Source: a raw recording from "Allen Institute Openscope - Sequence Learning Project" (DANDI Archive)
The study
Head-fixed mice on a running wheel passively watch three 2 s greyscale natural movie clips (A, B, C) while several visual cortical areas are imaged. It asks whether cortical neurons come to predict a learned sequence, and whether any such prediction is shared between areas.

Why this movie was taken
It is one of many recordings made before, during and after training, not chosen for its content. Male mouse 684475 (105 days old, Cux2-CreERT2;Camk2a-tTA;Ai93) carries GCaMP6f in upper-layer excitatory neurons, brighter when a cell fires. Anteromedial visual cortex (AM), 270 µm deep, about 60 min into a training session: after 500 A-B-C repeats, clips and grey screen come in random order, back to back. One earlier training session is on record. Left: fluorescence. Right: dF/F against each pixel's median in this clip, 0% (black) to +35% (white), extra smoothing. Four raw frames are averaged per frame, about 0.42 s apart, 0-59.26 s; 1.21 µm pixels. Motion-corrected by the authors; no bleaching correction. Flickering speckle is noise; the authors' cell segmentation failed. Grey onsets: 4.8, 6.8, 12.8, 14.8, 20.8, 24.8, 46.8, 56.9 s; other 2 s slots are clips. Running speed is about 0 (at most 1 cm/s in any 3 s mean).

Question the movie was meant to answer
Which cells in this field change in brightness, when, and is there any relation to the clips or grey screen?

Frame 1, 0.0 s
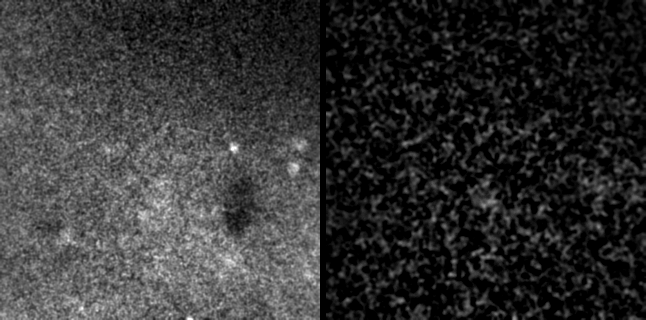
This is a patch of upper-layer cortex in AM, a higher visual area that receives input from primary visual cortex and the thalamus and exchanges feedback with other areas. Its excitatory pyramidal neurons carry GCaMP6f. Spikes open voltage-gated calcium channels, calcium binds the sensor, and the cell brightens quickly, then fades over several hundred milliseconds. Bursts are much easier to see than single spikes: in this mouse line, at a similarly wide field, about one in six single spikes and one in four spike pairs were detectable (PMC8060029). Axons and dendrites packed between the cell bodies add a diffuse neuropil glow that can rise when many inputs are active together. After hundreds of A-B-C repeats, the random order breaks the learned sequence, so responses here could reflect the images themselves, a violated expectation, or ongoing internal activity.

At this moment a clip is on screen and no cell-sized spot stands out from the noise in dF/F, although the whole field sits about 2% above its usual level, perhaps from neuropil activity. In raw fluorescence, a few compact bright bodies, probably somata or thick processes, sit in hazy neuropil; brightness alone does not mean they are firing. The dark oval is probably a blood vessel, which lacks sensor, and the dim far edge may be shadowed by vessels above. The mouse is still, a state in which fewer AM cells were tuned to visual speed in another study (27%, against 43% when running; PMC12796763).

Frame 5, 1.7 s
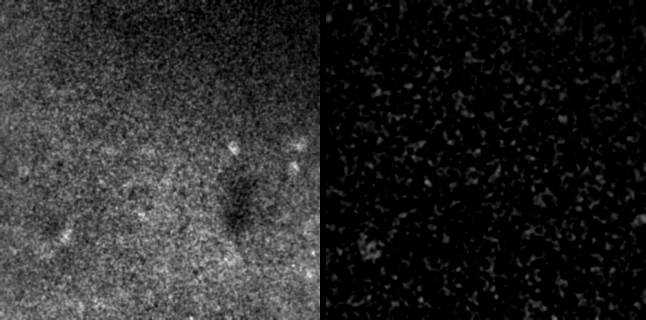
Activity here is sparse and weak, with small candidate events at different places and no shared response. Just beyond the presumed vessel, a compact spot rises in dF/F at 0.4 s, is dimmer and more diffuse at 0.8 s, and is gone by 1.3 s. That fits a brief calcium rise in a small cell body or process, with GCaMP6f fading as calcium is cleared. It began before the clip changed at about 0.8 s, so the new clip cannot have triggered it.

At 1.7 s, about 0.9 s into that clip, a roughly cell-sized, partly ring-like patch appears beside the bright body near the opposite edge of the field. It could be a soma whose nucleus excludes the sensor, but one frame cannot establish firing.

The field-wide glow falls from its level at 0.0 s to slightly below usual by 1.7 s, so any shared neuropil activity at the start was brief and did not bring cells with it.

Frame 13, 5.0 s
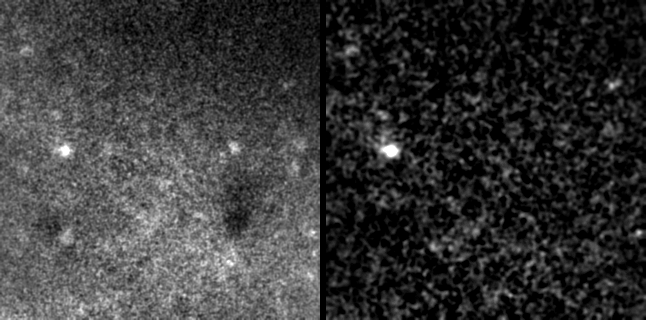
A compact, soma-sized body on the side of the field away from the presumed vessel gives the first convincing calcium rise. It appears weakly at 4.6 s, then exceeds +35% dF/F at 5.0 s and stands out in raw fluorescence. A fast climb over two frames fits a pyramidal neuron firing a burst, its calcium accumulating faster than it is cleared. Grey screen began at 4.8 s, so this could be an offset or grey response, but the earlier rise makes late-clip or spontaneous firing equally possible; each frame averages 0.4 s, too coarse to decide.

Weaker spots near the field edges and a weaker partner beside the main neuron appear at 5.0 s, and the whole field lifts by about 3%. A few other cells and the surrounding neuropil may therefore have been briefly active too. The tissue texture stays in place and is not blurred, which makes movement or a large focus shift a poor explanation. Another spot at 4.6 s, near the margin, has mostly gone by 5.0 s.

The clip change at 2.8 s evoked no clear cellular response. The ring-like patch at 1.7 s vanished by 2.1 s and remains unconfirmed.

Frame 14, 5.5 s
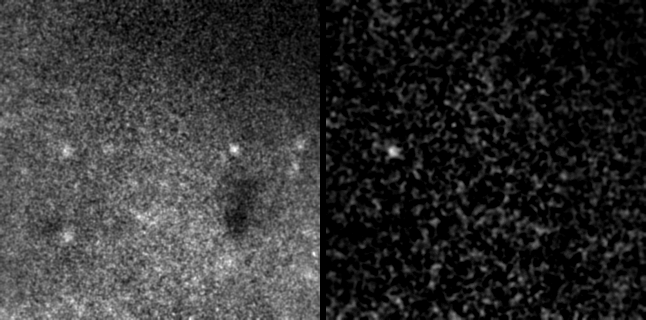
The responding neuron is now coming off its peak: its dF/F drops from above +35% to a smaller but still clear rise, and the soma is much dimmer in raw fluorescence. Partial decay over about 0.4 s fits GCaMP6f releasing calcium as pumps and exchangers clear it, with firing slowed or stopped.

The weaker spots vanish in this single step and the field-wide lift falls from about 3% to 1%. The bodies beside the vessel hold their places and the tissue texture is unchanged, so brain movement did not visibly produce the lift. A brief shared neuropil input fits better, with the edge spots as weak, short responses in other cells or processes, though one frame each is thin evidence.

About 0.7 s into the grey screen, no further cell has convincingly switched on, so there is no sign of a strong shared clip-offset response.

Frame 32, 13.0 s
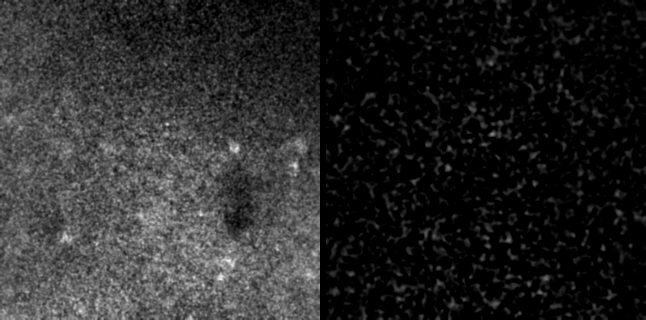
A second neuron, the persistently bright body beside the presumed vessel, now fires strongly. It is at rest at 5.5 s, far above +35% dF/F by 5.9 s, about 1.1 s into grey, and largest at 6.3 s. It then shrinks slowly while staying above +35% to 8.4 s, is modest at 8.8 s and near resting brightness by 9.2 s. Other bodies do not brighten with it, so focus shift cannot explain this. A brief burst seen by GCaMP6f would usually fade in under a second, so prolonged firing at a falling rate is likely.

The high signal falls within two consecutive grey slots (4.8–8.8 s), and its decline starts well before the next clip. Spiking during grey, slow activity after clip offset, or spontaneous bursting all fit; one episode cannot separate them. The first neuron has returned to baseline by 6.3 s, so the two cells overlap only as one fades.

Small mid-field spots at 6.7 and 8.0 s, and a faint patch near the vessel at 11.8 s, remain unconfirmed. No clear cellular response is visible during the two clips, and at 13.0 s, 0.2 s into new grey, none has yet appeared.

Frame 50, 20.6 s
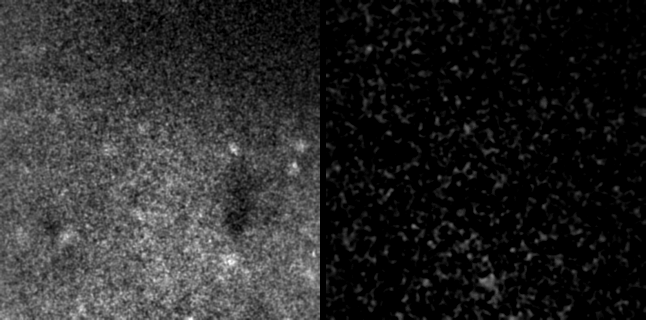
Activity passes between cells, then several overlap during the pair of clips. In grey, a mid-field cell flashes at 14.7 s and the bright body at the vessel's tip rises modestly, peaking at 15.6 s. Its immediate neighbour, inconspicuous before, exceeds +35% dF/F by 16.0 s as the tip body falls back, so this is a separate cell or process and not a focus shift. It stays high to 16.8 s and is near baseline by 17.7 s. Its firing began at least 0.8 s before the clip at 16.8 s, so that clip cannot have caused it.

During the clips more cells join. A neuron on the side away from the vessel is strong at 17.7 s, 0.9 s in. The body at the vessel's end farther from the shadowed edge exceeds +35% at 18.5–18.9 s. A neuron far from the vessel is raised from 18.1 s, above +35% at 18.9–19.3 s and back near baseline by 20.2 s; its rise preceded the clip change at 18.8 s. Weaker rises follow in mid-field cells at 19.8–20.2 s. This weakens any idea that strong activity is confined to grey, but the staggered onsets suggest individual drives, visual or spontaneous, and not one onset response.

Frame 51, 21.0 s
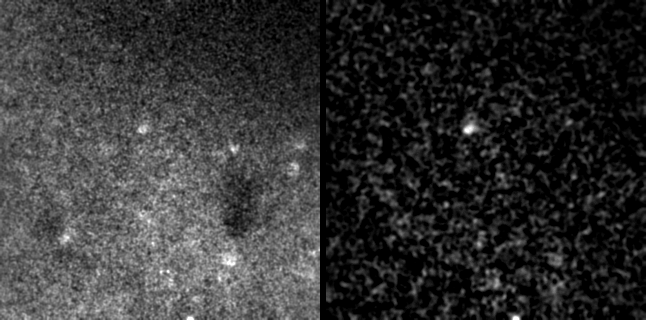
Two separate bodies now brighten in the same step. In mid-field, a compact body that was barely visible at 20.6 s reaches about +35% dF/F and stands out in raw fluorescence, which fits a pyramidal neuron (or a thick process) starting a burst and loading GCaMP6f with calcium. It lies where a cell flashed at 14.7 s and again, more weakly, at 19.8–20.2 s. A second body, cut by the field margin, rises about as strongly; it too was modestly raised at 20.2 s. Bodies beside the vessel hold their positions, so sideways movement is an unlikely cause, though a body cut by the margin is still the less secure event.

Grey began at 20.8 s, so an offset or grey response is possible. Both cells had already been active late in the clip, however, and each frame averages 0.4 s, so this may be a renewed bout of firing that only happens to meet the grey. The dF/F background also lifts slightly, as it did 0.2 s after grey onset at 5.0 s; synchronous neuropil input could cause that. Since 13.0 s, equally early in grey, showed nothing comparable, grey onset does not reliably recruit these cells.

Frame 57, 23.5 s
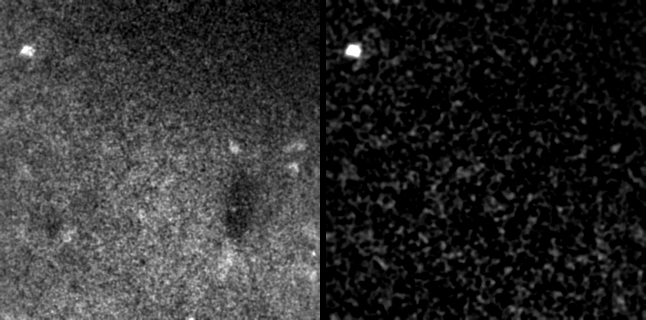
Activity passes from the mid-field neuron to a different cell as grey gives way to a clip. The mid-field neuron stays bright at 21.4 s, dips at 21.9 s, recovers to a strong rise at 22.7 s, then fades at 23.1 s and is at baseline by 23.5 s. Since GCaMP6f would clear a single brief burst sooner, it probably fired repeatedly through grey. The body beside the vessel's end farther from the shadowed edge rises modestly at 21.4 s and fades over the next second, less strongly than in the clip at 18.5 s. The marginal body stays bright to 21.9 s and fades by 22.7 s while the tissue holds still, which fits calcium clearance.

After the clip starts at 22.8 s, the neuron far from the vessel that was active at 18.1–19.3 s brightens faintly at 23.1 s and far exceeds +35% dF/F at 23.5 s, fitting a strong burst. Being quiet at 22.7 s, it is the clearest rise so far to follow clip onset, but its earlier firing spanned a change from clip to clip, and one trial cannot exclude spontaneous firing. The background lifts by about 3% at 23.1 s, before the neuron peaks, as brief shared input to the neuropil at clip onset might do.

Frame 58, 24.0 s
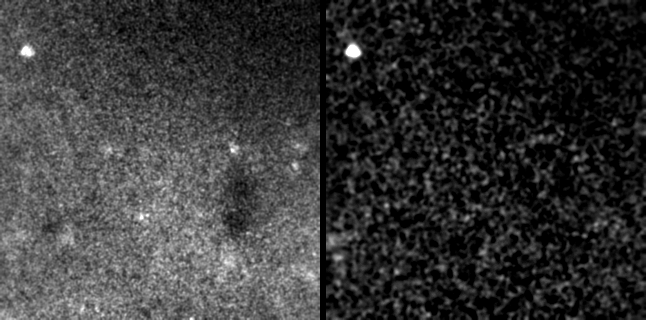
The neuron far from the vessel holds its calcium high about 1.2 s into the clip, while no other cell convincingly joins it. It is still well above +35% dF/F, and the area above that level is slightly larger than at 23.5 s. The first neuron had clearly faded one frame after its peak, so this lack of decay suggests continued spiking, although the display ceiling hides the true height. The bodies beside the vessel and the tissue texture are steady, making a focus artefact an unlikely source of its signal. Sustained drive from the clip fits, but so does a spontaneous burst.

The background dF/F lifts again by about 2–3%, having fallen back at 23.5 s, with faint diffuse patches near the margin on the side away from the vessel. These could be weak neuropil input, and the patches are too faint to count as cells firing.

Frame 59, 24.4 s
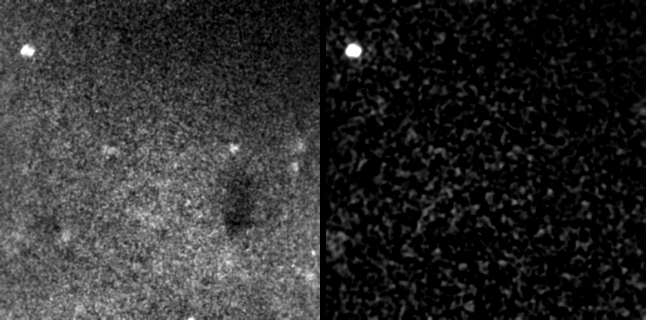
The neuron far from the vessel is still loaded with calcium about 1.6 s into the clip and remains the only convincingly active cell. It stays far above +35% dF/F and compact in raw fluorescence for a third consecutive frame. GCaMP6f should have faded visibly over this time after one short burst, so the cell has probably kept spiking, either driven by the clip or within a prolonged spontaneous burst. The display ceiling still hides whether its rate is rising or falling. The grey screen due at 24.8 s gives a useful test: a prompt decay would fit clip drive, though it would not prove it.

The background lift at 24.0 s has already reversed, and the small spot near the margin is lost, leaving only a faint diffuse patch there. Because the neuron stays high while its surroundings dim, its signal is not simply the shared background change. That brief lift gives no evidence that more cells were recruited.

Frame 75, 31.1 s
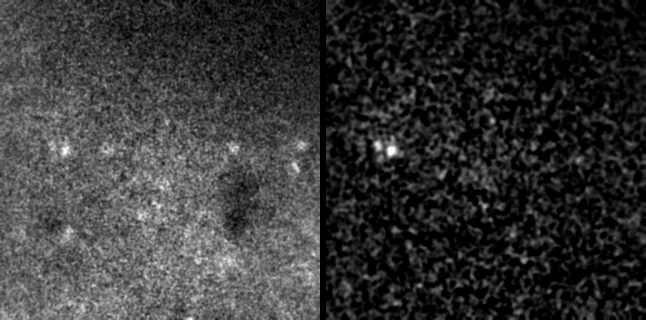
The far neuron's burst ends around the change to grey: its dF/F, far above +35% at 24.4 s, is shrinking by 24.8 s, modest at 25.2 s and only a faint trace by 25.6 s. The decay passes the test for clip drive without proving it, since a spontaneous burst could have stopped then too.

Firing then moves among other cells on the side away from the vessel. The first neuron of the movie, silent since its 5.0 s burst apart from a weak rise at 19.3 s, rises again at 24.8 s as grey begins, peaks at 25.2 s with a weaker partner beside it, and has almost cleared by 26.5 s. A different cell rises at 27.3 s and is strong at 27.7 s, about 0.9 s into a clip that followed grey; the same cell fired 0.9 s into the clip after grey at 17.7 s. It is at baseline by 28.6 s. The first neuron and its partner return at 30.7–31.1 s, around the clip change at 30.8 s.

All three strong bursts of the first neuron (5.0, 25.2 and 31.1 s) therefore begin within a frame of a stimulus change, twice into grey and once between clips. A transient response to change fits, but chance is possible, and the 0.4 s frames cannot exclude firing just before the change. The background lifts slightly, again without broad recruitment.

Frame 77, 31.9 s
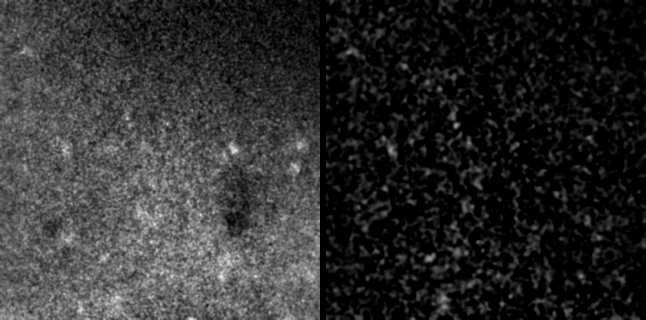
The pair of bodies stops signalling almost as soon as it appeared, and no other cell convincingly takes over. The stronger member falls from above +35% dF/F at 31.1 s to a faint, diffuse patch at 31.5 s and only a trace at 31.9 s, while its weaker partner is lost in the noise by 31.5 s. A fall this fast fits a short burst, with GCaMP6f dimming as calcium is cleared. Firing was therefore not sustained through the first 1.1 s of this clip, unlike the far neuron's burst at 23.5–24.4 s. A transient onset response or spontaneous firing is still possible.

The background lift reverses in the same step, so a small focus change may have exaggerated the peak or the partner. The main bodies beside the vessel persist, however, which makes that alone a poor explanation for so large a local drop. Faint spots away from the vessel at 31.9 s, including one near the field's corner, are unconfirmed.

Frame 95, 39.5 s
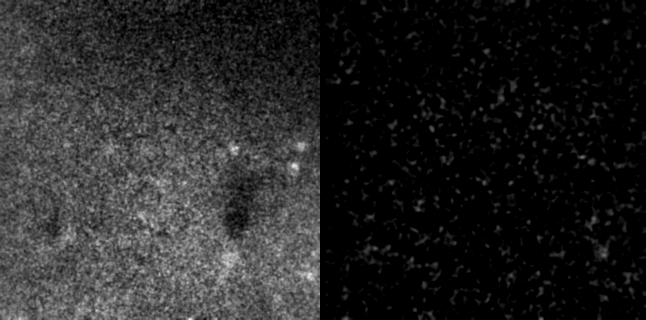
Through an unbroken run of clips, cells still fire mostly one after another. A neuron near the margin is strong at 32.4–32.8 s, having begun before the clip change at 32.8 s. The mid-field neuron that fired through grey at 21.0–22.7 s rises at 34.0 s, far exceeds +35% dF/F at 34.5 s, about 1.7 s into a clip, and fades by 35.3 s. A cell far from the vessel takes over at 34.9 s and is nearly clear by 35.7 s. Short bursts followed by GCaMP6f decay fit all three. A faint patch returns at the mid-field neuron's place at 38.2 s, perhaps a weaker firing episode.

One of the persistently bright bodies beyond the vessel is raised at 36.1 s, strongest at 36.6 s and still strong at 37.0 s, while its close neighbour does not change, so focus is a poor explanation. Its firing began about 0.7 s before the clip change at 36.8 s, so the new clip cannot have triggered it. It is at rest by 37.8 s. The pinpoint spots beside the vessel at 33.2 s remain unconfirmed.

By 39.5 s, 0.7 s into another clip, no cell is convincingly active and background dF/F is about 2.5% below usual. Neuropil input may have fallen; the bodies beyond the vessel stay as bright as usual. Clip onset again recruits no shared response.

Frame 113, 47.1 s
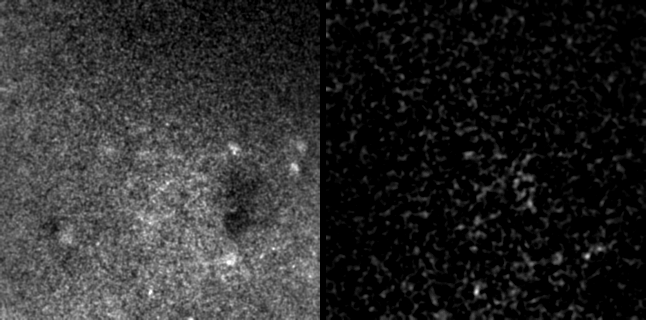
A neuron at the field margin beyond the vessel dominates this run of clips with two strong firing episodes. Only faint in raw fluorescence at 39.5 s, it is clearly raised at 39.9 s and far exceeds +35% dF/F at 40.3–41.2 s, with a short process lighting up beside it at 40.3 s, probably a dendrite. It is lower but clear at 42.0 s and nearly at rest by 42.9 s. It climbs again from 43.3 s, exceeds +35% at 44.1–44.6 s and is almost gone by 45.4 s. Steady bodies beside the vessel make movement a poor explanation. Both rises begin late in a clip, about 1 s before the changes at 40.8 and 44.8 s, so clip onset cannot explain either. Late-clip drive or spontaneous bursting fits.

Elsewhere, mid-field and near-margin cells rise modestly at 41.6–42.4 s. The neuron that fired at 5.0, 25.2 and 31.1 s bursts again at 45.0 s, with its partner, just as the clip changes at 44.8 s; that is its fourth strong burst within a frame of a stimulus change. A cell far from the vessel follows at 45.8 s.

At 47.1 s, 0.3 s into grey, no soma convincingly responds. The pinpoint spots are smaller than somata and remain unassigned.

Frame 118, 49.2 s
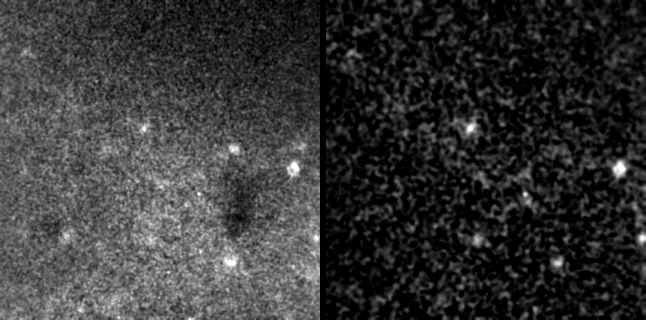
Firing passes from one cell that was active in grey to several that overlap near clip onset. The persistently bright body at the vessel's end farther from the shadowed edge is at rest at 47.5 s. It far exceeds +35% dF/F from 47.9 to 48.8 s, then drops sharply by 49.2 s, 0.4 s into the clip. The three-frame plateau suggests repeated spiking. This body also rose modestly in grey at 21.4 s, but it was strong during clips at 18.5–18.9 s, which argues against a preference for grey.

The mid-field neuron toward the shadowed edge that fired at 21.0–22.7 and 34.5 s lights up at 48.8 s and stays raised at 49.2 s, so its firing may have started just before or just after onset. Beyond the vessel, one bright body is faintly raised at 48.3 s and strong at 49.2 s, while its close neighbour stays dim, which argues against focus alone. A marginal body also appears, with a fainter mid-field patch. Several cells therefore overlap, as a smaller group did during the clips at 18.5–19.3 s. Background dF/F rises by about 2.5% too while the tissue holds still, so shared input to neuropil and cells may contribute.

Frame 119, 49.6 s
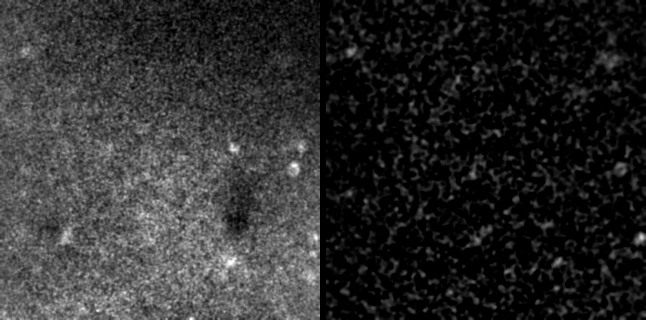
The overlap near clip onset collapses within one frame, about 0.8 s into the clip. The mid-field cell toward the shadowed edge drops to the noise, and the body beyond the vessel falls from above +35% dF/F to a faint trace. That suits short bursts with GCaMP6f fading as calcium is cleared, not firing sustained by the clip. The body beyond the vessel now shows a ring in both views, as expected for a pyramidal soma whose nucleus excludes the sensor, which strengthens its identity as a neuron.

The background falls in the same step, so part of the overlap may have been shared neuropil input. The vessel-side bodies hold their places and sharpness, which makes movement or a large focus shift unlikely.

The marginal body stays clearly raised, and a small body at the far corner, faint at 49.2 s, is modestly brighter. It lies where the far neuron burst at 18.1–19.3 and 23.5–24.4 s, so it is probably that cell firing weakly, again after a change from grey to a clip. Calcium therefore does not fall everywhere together.

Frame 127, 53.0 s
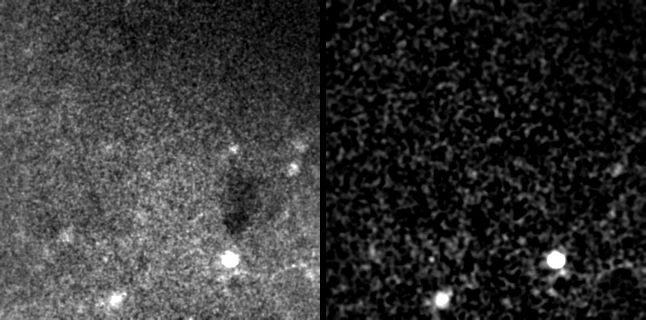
The neuron at the vessel's end farther from the shadowed edge enters its strongest burst yet, this time during clips. Its dF/F is modest at 50.9 s, dips, is clear at 51.7 s, then far exceeds +35% from 52.1 to 53.0 s, spanning the clip change at 52.9 s. Thin processes running out from the soma light up with it at 52.1–52.5 s, when the background is low. They are probably dendrites in which back-propagating spikes open calcium channels; focus shift alone would not explain both. Having fired strongly in clips and in grey, this cell shows no clear preference.

Before this, several cells overlap. The marginal body raised at 49.2 s climbs to its peak at 50.4 s and is almost gone by 50.9 s. A mid-field cell rises faintly at 50.0 s, peaks as a broad, uneven patch around 50.9–51.3 s and is nearly gone by 52.5 s, so its activity began before the 50.8 s clip change. The mid-field neuron nearer the shadowed edge, last active at 49.2 s, is modest at 50.0–50.4 s and strong at 50.9 s only. The near-margin neuron that fired at 32.4 s rises at 51.3 s, is quiet by 52.5 s, and is strong at 53.0 s, too close to clip onset to assign a cause. The corner body has faded.

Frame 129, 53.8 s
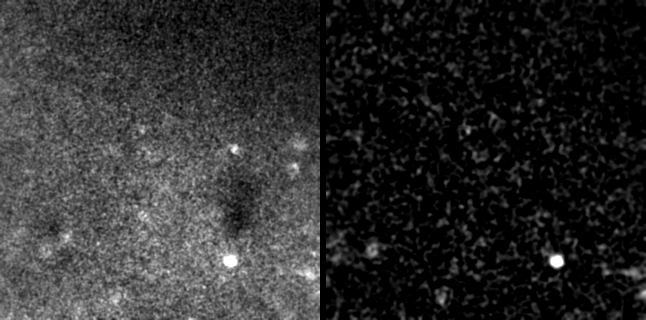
The neuron at the vessel's end farther from the shadowed edge keeps its calcium high about 1 s into the clip, while the neuron near the margin winds down. The first stays far above +35% dF/F, though its saturated core is less than half the area it had at 53.0 s. A short burst would have faded more, so spiking probably continues at a lower rate, or a very large calcium load is still clearing. The near-margin neuron drops by 53.4 s to a faint, partly ring-like patch at 53.8 s, fitting a brief burst.

The thin processes near the sustained soma fade by 53.4 s. They were clearest at 52.1–52.5 s, when the background was low, so the later fall in background does not explain their loss; dendrites clearing calcium faster than the soma, as spiking slows, fits.

One bright body beyond the vessel, modest at 53.0 s, rises clearly at 53.4 s, without its neighbour, and is back near rest at 53.8 s. The marginal neuron that burst at 40.3 s is weakly raised at 53.4–53.8 s. Faint patches far from the vessel remain unconfirmed. The cells follow separate time courses within the same clip.

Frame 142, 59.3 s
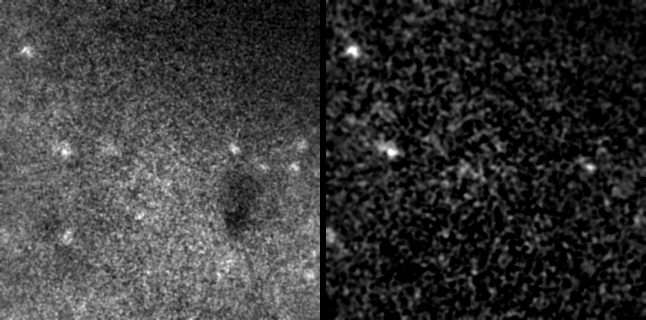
The long burst ends before its clip does: the neuron at the vessel's end farther from the shadowed edge falls from far above +35% dF/F at 53.8 s to a small trace by 54.6 s and is at rest by 55.5 s. That fits spiking stopping and calcium being cleared, not the clip's end at 54.9 s shutting it off. The mid-field neuron toward the shadowed edge is then raised from 55.1 to 56.3 s, starting as the next clip begins, and quiet by 56.7 s. Clip drive fits, as does spontaneous firing. Soon after grey begins at 56.9 s, the neuron that fired at 5.0, 25.2, 31.1 and 45.0 s is clearly raised at 57.2 s and gone by 57.6 s. Two small spots near the field's edge and a broad mid-field patch at 57.6 s are weaker and gone by 58.4 s.

At 59.3 s, 0.4 s into a clip, three separated bodies are raised: the far neuron near the corner, the neuron just seen in grey with its weaker partner, and a smaller one just beyond the vessel. As at 49.2 s, background dF/F rises too, by about 3%, with the tissue steady, so shared input at clip onset may contribute. The recording ends here. Most bursts were staggered, but the neuron with the partner has begun all six of its strong bursts within a frame of a stimulus change, into grey or into a clip.

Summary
Upper-layer pyramidal neurons in AM report spiking as calcium-bound GCaMP6f; firing brightens a soma, and calcium clearance dims it. In this nearly motionless mouse, visible activity was sparse: cells fired bursts lasting about 0.4 s to 3 s, mostly staggered, and isolated spikes would usually be missed in this mouse line (PMC8060029). One neuron away from the vessel peaked at 5.0 s, then the bright body beside the vessel fired at 5.9–8.4 s, both during grey. The vessel-tip neighbour fired in grey at 16.0 s, followed by overlapping cells in the next two clips (17.7–19.3 s). A mid-field cell fired through grey (21.0–22.7 s), then the far neuron during a clip (23.5–24.4 s). A marginal neuron burst twice (40.3 and 44.1 s), both times before a clip change. The neuron at the vessel's end farther from the shadowed edge fired in clips (18.5 s), in grey (47.9–48.8 s), and most strongly across two clips (52.1–53.8 s). Groups of cells overlapped at 18.5–19.3, 49.2–51.3, 53.0–53.4 and 59.3 s.

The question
Partly. About fifteen bodies change clearly, several of them repeatedly. No population of somata responds at every change: 13.0 s, early in grey, and 39.5 s, early in a clip, show no convincing soma, and several bursts begin 0.7–1 s before a change (16.0, 36.1, 39.9 s). Three ties are possible. The 5.0 s neuron has six strong bursts (5.0, 25.2, 31.1, 45.0, 57.2, 59.3 s), and each begins within a frame of a stimulus change, three into grey and three into clips. The far neuron rises after all three changes from grey to clip A (23.1, 49.2, 59.3 s; the second faint), but also during clip C (18.1–19.3 s, weakly 35.3 s). A third neuron fires 0.9–1 s into clip C in three of six showings (17.7, 19.8, 27.7 s). These were picked out after looking at many cells, and the trials are few, so chance remains open, and learning or prediction cannot be judged.

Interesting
1. *The change-locked neuron.* It could signal any abrupt change in the image, or be chance among many cells; 0.4 s frames cannot tell firing just after a change from firing just before it, as a prediction would give. I am sure it is one cell, unsure of the lock. Test: align its full-rate trace to all changes in the session, against shuffled onset times.

2. *Prolonged bursts that cross stimulus changes (vessel-end neuron, 52.1–53.8 s, with its dendrites lit).* Recurrent drive or intrinsic excitability could sustain firing; a large calcium load clearing slowly is an alternative. I am confident the signal is long, but not why. Test: faster imaging with cell-attached recording, and longer grey periods to see whether such bursts occur without clips.

3. *Background lifts of 2–3%.* Four of the six largest (23.1, 31.1, 49.2, 59.3 s) fall just after clip A begins; the others are at 5.0 and 24.0 s. On average clip A onsets lift the field by about 1.2%, against about 0.5% for other onsets. A similar, weak bias toward clip A appears in this mouse three days earlier, and grey onsets stand out in neither recording. The tissue did not shift or blur visibly, so shared axonal input to neuropil is more likely than movement, though a slight focus change remains possible. Test: average the lifts by clip over the whole session and add a calcium-insensitive second fluorophore.

